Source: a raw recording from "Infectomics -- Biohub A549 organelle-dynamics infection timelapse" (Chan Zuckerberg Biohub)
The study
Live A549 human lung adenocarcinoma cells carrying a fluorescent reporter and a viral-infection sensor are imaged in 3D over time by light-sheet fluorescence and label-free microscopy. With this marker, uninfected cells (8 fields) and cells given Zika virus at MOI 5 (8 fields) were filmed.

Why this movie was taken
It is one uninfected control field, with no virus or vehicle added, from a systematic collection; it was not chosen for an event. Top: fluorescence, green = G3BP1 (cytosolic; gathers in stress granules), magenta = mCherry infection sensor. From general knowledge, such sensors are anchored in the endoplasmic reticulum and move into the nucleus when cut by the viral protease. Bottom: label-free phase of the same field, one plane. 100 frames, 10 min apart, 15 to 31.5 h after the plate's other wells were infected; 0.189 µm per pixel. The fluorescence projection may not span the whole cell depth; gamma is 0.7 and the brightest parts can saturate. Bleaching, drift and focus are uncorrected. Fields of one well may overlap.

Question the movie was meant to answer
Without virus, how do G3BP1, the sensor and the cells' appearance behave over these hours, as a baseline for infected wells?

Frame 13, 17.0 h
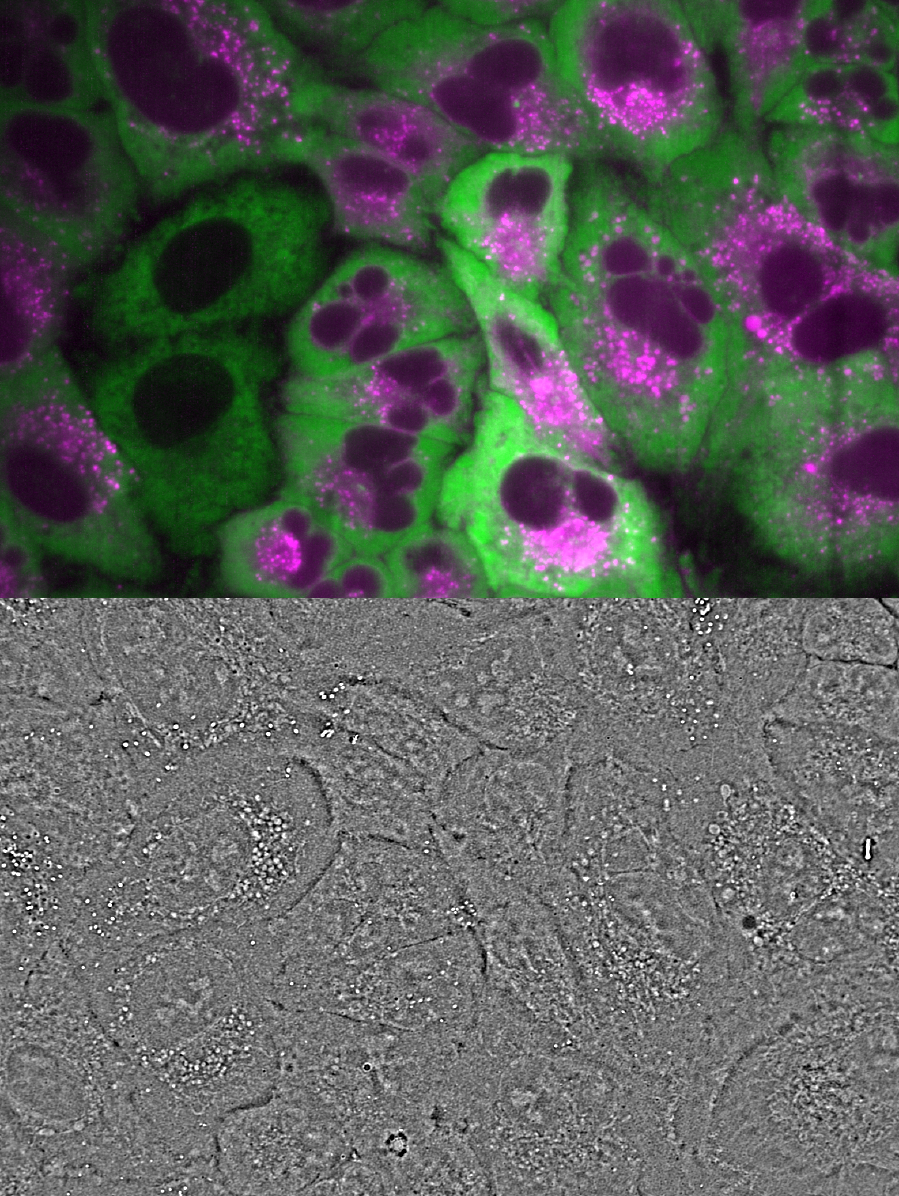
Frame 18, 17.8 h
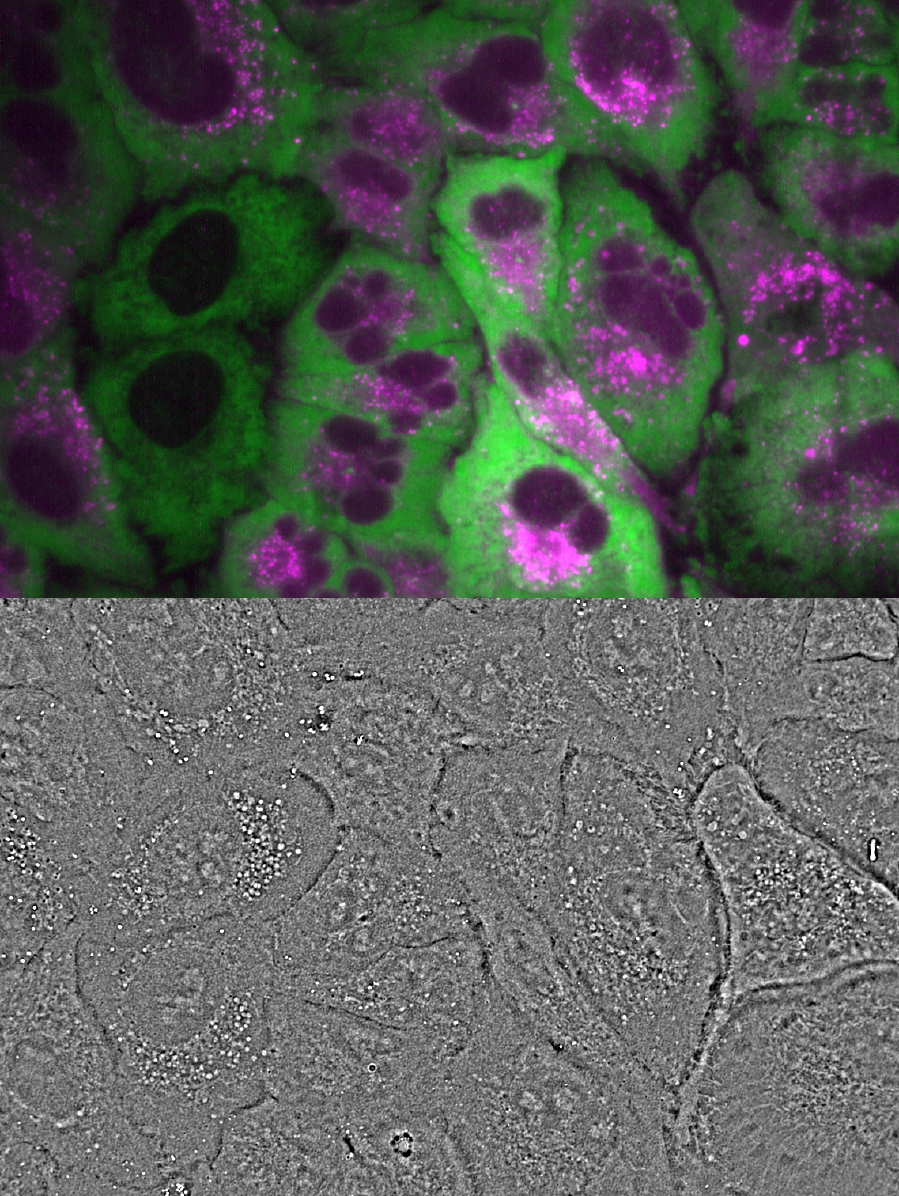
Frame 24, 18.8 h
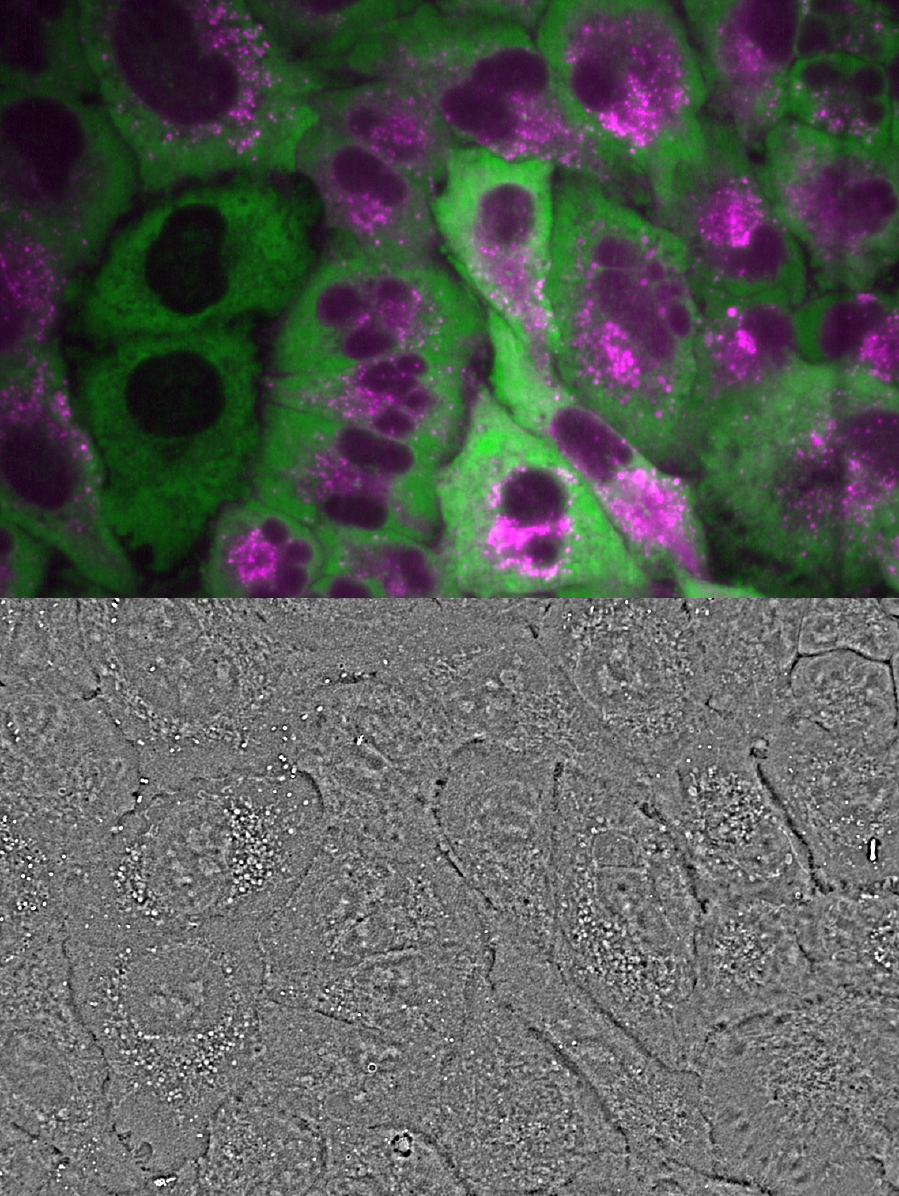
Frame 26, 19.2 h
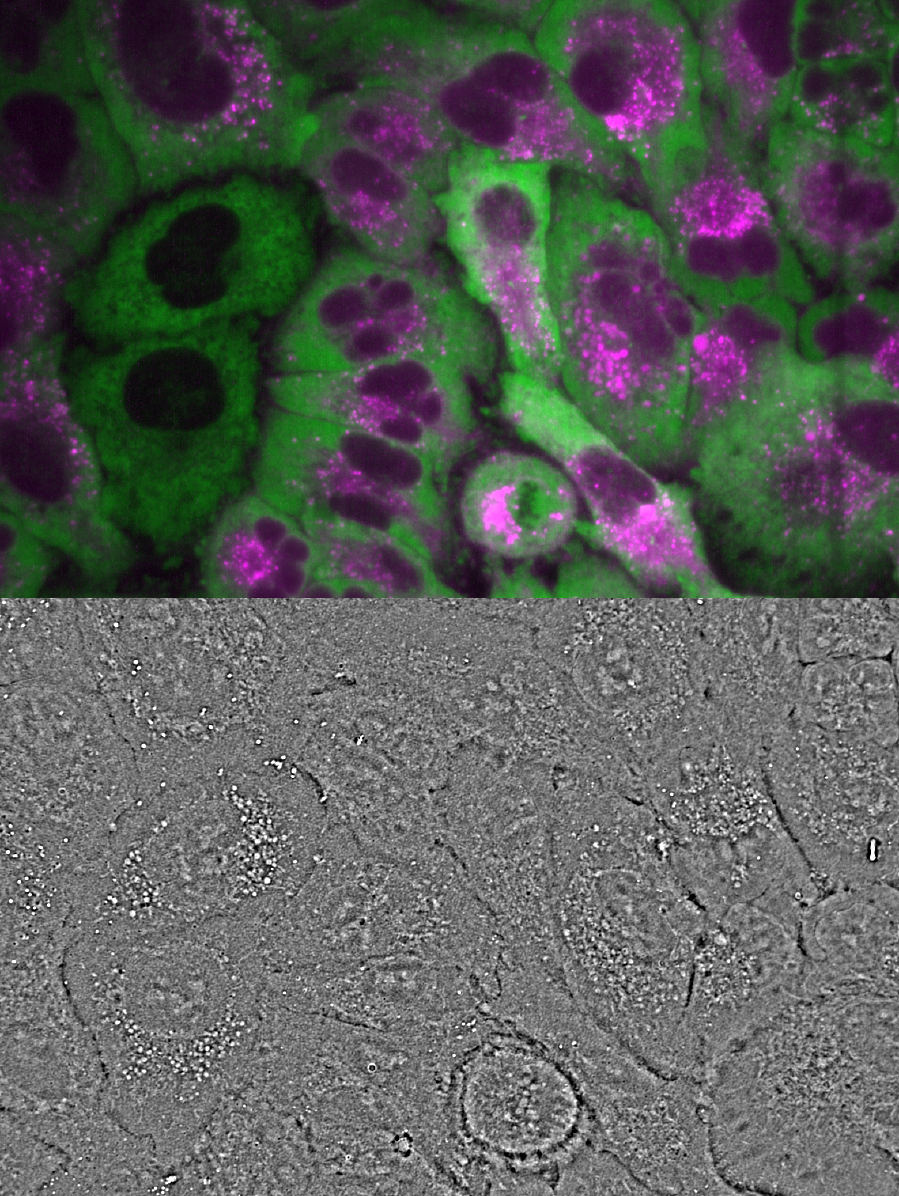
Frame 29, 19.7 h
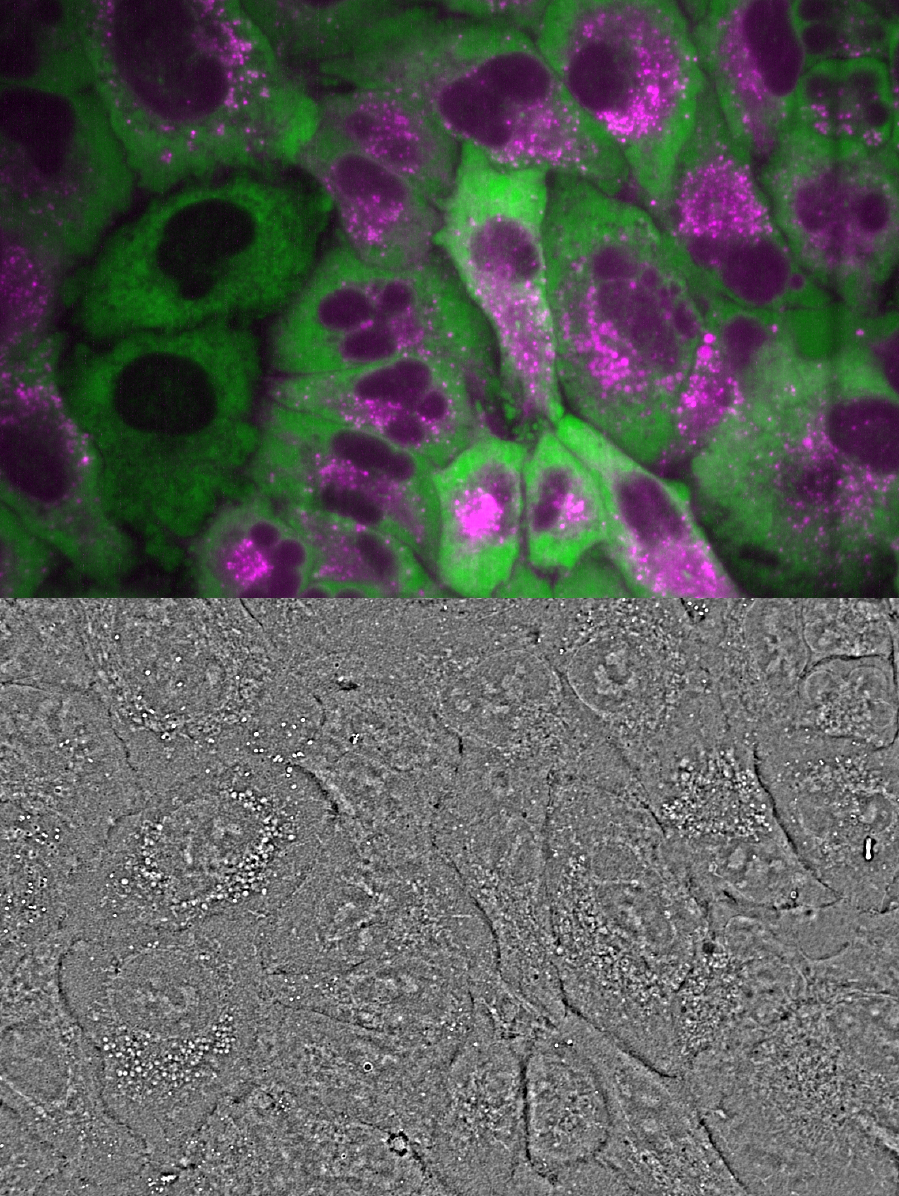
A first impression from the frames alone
Two-nucleus cell apparently divides three ways, while another makes two daughters. Both nuclei lose their boundaries together, the cell rounds, and by 18.5 to 18.8 h three bodies each carry puncta beside a nucleus. The bright binucleate cell, about an hour later, gives only two. Extra centrosomes are known to either cluster or form multipolar spindles, so one sheet may show both outcomes. The third daughter is uncertain because the mother touched the field edge.

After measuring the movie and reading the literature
Two-nucleus cancer cell splits into three cells
An untreated lung cancer cell that seemed to contain two nuclei rounded up once and very probably split into three cells, a known error of division seen once here among about 29 divisions whose outcome could be read.

Tests first. The claim needs an overlapping field, the z-stack or labels for DNA, spindle poles and membrane. None is available: the two other B3 fields do not contain this cell, by a matching test that recovers the main movie's own next frame. What follows rests on one projection and one phase plane, in one event.

A cell with two nuclei usually carries extra spindle poles. In mitosis it can gather them into two groups, or divide three or four ways. The first reader proposed one of each here.

The three-way event holds up. From frame 2 to 17 a sensor-bearing cell has two nuclei with no visible boundary between them. Between frames 17 and 18 both lose their outlines and one rounded body appears. At frame 22 three bodies meet at one junction, and over the next 20 minutes each has a growing nucleus, a green rim toward the junction and puncta facing away.

The doubt was that the mother touched the edge. At frames 20-21 her G3BP1 outline closes inside the field with a dim gap beyond it (38 and 33, against 94 before and 103 after). The right nucleus first appears inside her former outline (1.00, 1.00, 0.84 at three thresholds) and then extends outward. Against this, the phase outline at frame 20 still reaches the edge, phase texture at the margin does not look empty, the lower-left nucleus is faint at frame 22, and the reporter ratio gave no support.

Could the data handling have made it? The projection could hide a cell lying above or below the mother, and this cannot be excluded. A fixed dark stripe crosses the right nucleus and distorts its area, but the nucleus is darker than the stripe. A repeated or spliced frame is unlikely, since neighbours are continuous and phase and fluorescence agree at frame 22. No averaging was used in the images.

By eye, 1 of about 29 divisions that could be read in four uninfected movies was three-way; edge and crowded events were left out, and the infected movie was not viewed.

The contrast between two binucleate cells is weak: the bright cell made two daughters, but its nuclear bodies were unequal. Centrosome clustering is untested, as is the origin of the two nuclei.

Binucleate human bronchial cells dividing tripolar or bipolar are already filmed (PMC5355243), and spontaneous tripolar mitosis is reported in MCF10A at about 1-2% (PMC13325660). What remains is one more example, and a reminder that abnormal division in this baseline needs no virus.

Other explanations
1) The right-hand body is a neighbour that entered from outside: about 5%. For: the mother reached the edge at frames 18-19, in phase also at frame 20, and the margin refills between frames 21 and 22. Against: a G3BP1-poor gap at the margin at frames 20-21, the right nucleus first appearing inside the mother's outline and then extending outward, and its telophase-like look in step with the other two. 2) Two adjacent mononucleate cells dividing together, one of four daughters out of view: about 5%. For: no membrane label. Against: one outline and one ring of puncta at frames 18-20. 3) Incomplete cytokinesis with later rejoining of two daughters: not excluded as a later fate; boundaries are visible between all three at frames 22-23. 4) Imaging or processing artefact: about 3% (projection, stripe, focus or frame splice; see report). 5) Clustered versus multipolar centrosomes in two cells of the same kind: untested, and the comparison is weak because the second cell may have had one nucleus with a large lobe or micronucleus; in another B3 field cells with lobed nuclei divided two ways.

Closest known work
Nearest, PMC5355243 (passages opened): live imaging of human bronchial epithelial and mesothelial cells; a binucleate cell divided tripolar into three daughters and another bipolar into two, with chromosome counts by FISH. Same pair of outcomes; differs in cell type, asbestos exposure and known chromosome content. What is left as new is only one more example, in untreated A549 cells carrying these two reporters. PMC3208627 (passages opened): binucleate cells made with cytochalasin B divide bipolar or multipolar, with p53-dependent centrosome clustering; here no drug and no centrosome label. PMC13325660 (passages opened): spontaneous tripolar mitosis in MCF10A at about 1-2%, with high survival. PMC2289843 (passages opened): multipolar mitoses in WiT49, SW480 and HEK293, with time-lapse of HEK293. PMC11287020 (opened, no match to the words searched; abstract): after genome doubling, cell lines differ between clustered and multipolar mitosis. Not opened, abstracts only: PMC12128980 and PMC6199859, PMC6721694.

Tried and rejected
Whole-field cross-correlation for overlap with the other B3 fields gave high scores at offsets that changed from frame to frame on tiny overlaps, while phase locked near zero offset, probably on the fixed optical marks; replaced by high-pass strip matching with a positive control. G3BP1/sensor ratio as a test of kinship was dropped: the daughters did not share the mother's ratio in fixed boxes (mother 0.72-1.21, daughters 0.78-1.90 at frame 22 and 2.13-5.65 at frame 24), because it changes with position and mitotic exit, so it gives no support. Sensor brightness at the right margin did not separate the rivals: it stays low at frames 20-21 (94, 97) and rises to 414 by frame 23, as either a spreading daughter or an entering cell would give. Phase variance at the margin was highest at frames 20-21 (52-55, others 31-42), so phase does not show an empty margin as G3BP1 does; halo and cell edges may explain it. Three other suspect events were inspected: field_B_3_001001 frames 60-80 and main frames 78-100 look two-way; field_B_3_001000 frames 3-18 is cut by the edge. Infected movie not viewed; fluorescence of the main-movie division at frames 33-36 not viewed.

